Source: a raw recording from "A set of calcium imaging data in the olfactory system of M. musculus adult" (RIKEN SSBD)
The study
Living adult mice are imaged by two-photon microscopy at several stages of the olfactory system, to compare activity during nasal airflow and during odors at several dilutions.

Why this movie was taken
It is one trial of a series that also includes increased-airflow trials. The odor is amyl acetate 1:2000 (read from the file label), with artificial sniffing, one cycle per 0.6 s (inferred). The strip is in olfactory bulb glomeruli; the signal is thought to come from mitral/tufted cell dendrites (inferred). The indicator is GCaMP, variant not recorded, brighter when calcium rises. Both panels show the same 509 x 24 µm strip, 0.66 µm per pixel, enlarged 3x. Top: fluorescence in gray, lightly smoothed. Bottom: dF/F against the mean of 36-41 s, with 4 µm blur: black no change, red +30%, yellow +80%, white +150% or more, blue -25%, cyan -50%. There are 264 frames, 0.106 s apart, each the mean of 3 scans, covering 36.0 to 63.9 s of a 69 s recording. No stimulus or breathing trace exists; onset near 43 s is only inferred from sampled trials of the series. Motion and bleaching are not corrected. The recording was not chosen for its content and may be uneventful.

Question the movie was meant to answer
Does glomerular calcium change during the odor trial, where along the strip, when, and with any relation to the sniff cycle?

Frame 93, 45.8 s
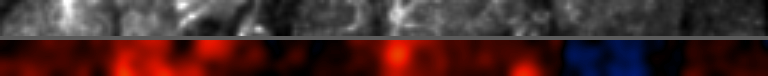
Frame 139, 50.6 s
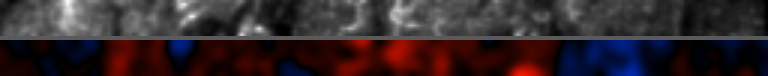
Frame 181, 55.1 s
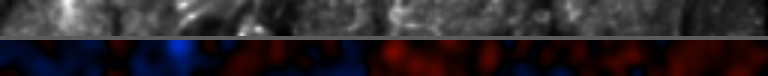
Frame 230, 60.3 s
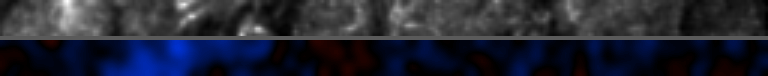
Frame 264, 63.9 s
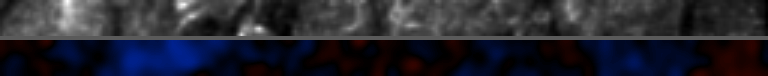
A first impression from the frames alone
Delayed, lasting calcium undershoot in one glomerulus after the odor response ends. This compartment, recruited for several seconds, passes below baseline about a second after the shared end of excitation. It deepens over 2-3 s to about 15% low and stays low to the last frame, more than 8 s later. The more strongly excited branched processes fall only 3-6% below baseline, so depth does not follow response size. The kymograph shows sniff stripes persisting inside the undershoot, and the notes measured the swing at less than half its pre-odor size. The notes also report a similar undershoot after increased airflow. Fatigued sensory axons, lasting presynaptic inhibition or intrinsic mitral/tufted hyperpolarization are candidates. One rival not raised in the notes is vascular: odor is known to increase glomerular blood flow after a delay of seconds, and a dilating vessel above the tissue would dim it. Dimming of 15% would scale the swing by about 15%, however, not by more than half.

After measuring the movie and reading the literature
One odor-excited patch goes quiet after the odor
In one mouse, a patch of the brain's smell center that pulsed with every sniff became dimmer than before and lost about half of its sniff pulse for at least 8 seconds after an odor ended; it dimmed again after extra airflow, together with all the other strongly sniff-pulsing patches.

No blank trial, repeat odor trial, flow record or sensory-axon imaging exists, so the cause cannot be decided. What follows is one animal, one field, one odor trial and one airflow trial.

Many compartments of this strip pulse at 1.67 Hz with the artificial sniff. The one with the largest swing, B1 at x=116-165, is excited by amyl acetate, decays, and from 55.8 s lies below baseline to the last frame, about 14 baseline SD deep. The depth is 13.5% on the dF/F panel and 21-25% on the gray panel, whose black level is unknown. D, excited more strongly at first, returns to within 5% of baseline. Frame averaging, blur and the excerpt could not make a fall confined to one region; the excerpt does hide recovery. Motion, defocus and bleaching were checked and do not account for it.

The sniff swing in B1 falls to 0.48 of its resting size while the mean falls to 0.77, and is already reduced during the odor, without a phase change against C. This suggests lost sniff drive, though indicator nonlinearity may add to it. Other results cut against a simple story: F also loses swing during odor, without an undershoot, and recovers; the bright processes go below baseline during odor with no net excitation, so the region is not uniform and a dimming overlay is not excluded.

In the airflow trial B1 undershoots again, and C and F, near baseline after odor, fall 20-30%. Counting 9 compartments in both trials with cut-offs set afterwards, 8 of 10 that were sniff-driven and recruited undershoot, 1 of 3 sniff-driven but not recruited, and 0 of 5 hardly sniff-driven. In the odor trial alone it is 2 of 4. The between-trial relation in sniff-driven bins is strong (rho -0.83) but bins are correlated, and a circular shift over all bins gives 1 of 57. All six sniff-driven compartments fall after airflow, which a lower delivered flow would also produce.

I keep a narrow claim: one sniff-driven region is depressed below baseline for at least 8 s after odor, most likely through lost ongoing sniff drive. Suppression of odor-excited mitral/tufted glomeruli after odor is published (PMC13066794), as are glomerular habituation through reduced input (PMC4585128) and airflow support of resting calcium (PMC13116878). What is left as new is the joint loss of sniff swing, in this region. The likely source paper could not be read.

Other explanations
Focus drift or motion (3%): shift <=0.15 px, sharpness kept; different compartments fall in the two trials. Axial drift confined to one place was not tested by z-stack.
Bleaching (1%): flat baseline, tied to stimulus end, neighbors spared.
Vascular dimming (10%): predicts equal factors for mean and swing; B1 swing falls well beyond the mean (0.48 against 0.77). For it: the processes dim by the same factor as B1 with no net excitation, B1 pixels scale by a common factor (0.73, r 0.98), deepest dimming sits where excitation was nil (x about 180), and C after airflow is close to equal factors. Vessels not imaged.
Indicator nonlinearity exaggerating the swing loss: not excluded (it does not cause the undershoot). Cycle mean and swing correlate at baseline, r 0.49 in B1 and 0.04-0.76 elsewhere in the odor trial.
Lower delivered flow after the stimulus: low for odor (5%), since C and F keep their swing (1.08, 1.07). For the airflow trial it is a strong alternative (about 40%), as all 6 sniff-driven compartments fall together; it would remove most of the cross-trial support.
Lateral inhibition (10%) and intrinsic mitral/tufted hyperpolarization (about 15%, included in the best reading): not tested.

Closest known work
Nearest: PMC13066794 (opened, passages): in mouse mitral/tufted glomeruli (Thy1-GCaMP6f, two-photon), units excited by odor are suppressed after it, with long-lasting inverted patterns. Same: cell type (inferred here), suppression after odor. Left as new: the simultaneous loss of sniff swing, and the same region falling after airflow; neither seen in the passages read.
PMC4585128 (opened, passages): 30 s odor lowers later glomerular responses to 70% at 1 min; nerve stimulation unimpaired, so input adapts. No resting undershoot in passages read.
PMC8474650 (opened, passages): output adapts more than input (0.71, 0.88); 18 of 500 output measurements turn from excitation to suppression on repeated odor.
PMC13116878 (opened, passages): plugging a nostril lowers resting glomerular calcium, the premise used here.
PMC5719977 and PMC3610170, opened in passages: adaptation and habituation of mitral cell or glomerular signals; no undershoot found.

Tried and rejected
A general rule 'sniff-driven and recruited means undershoot': 8 of 10 overall but 2 of 4 in the odor trial; dropped as a rule. Undershoot from response size alone: rho -0.09 in odor, -0.88 after airflow. Swing loss during stimulation as a general precursor: seen in B1 during odor, also in F without undershoot, not during airflow. Phase change of the sniff signal after odor: a fit-frequency artefact; against C phases stay put. Phase cancellation as the cause of the B1 swing loss: not seen. Defocus, drift, bleaching, saturation, repeated frames: checked.

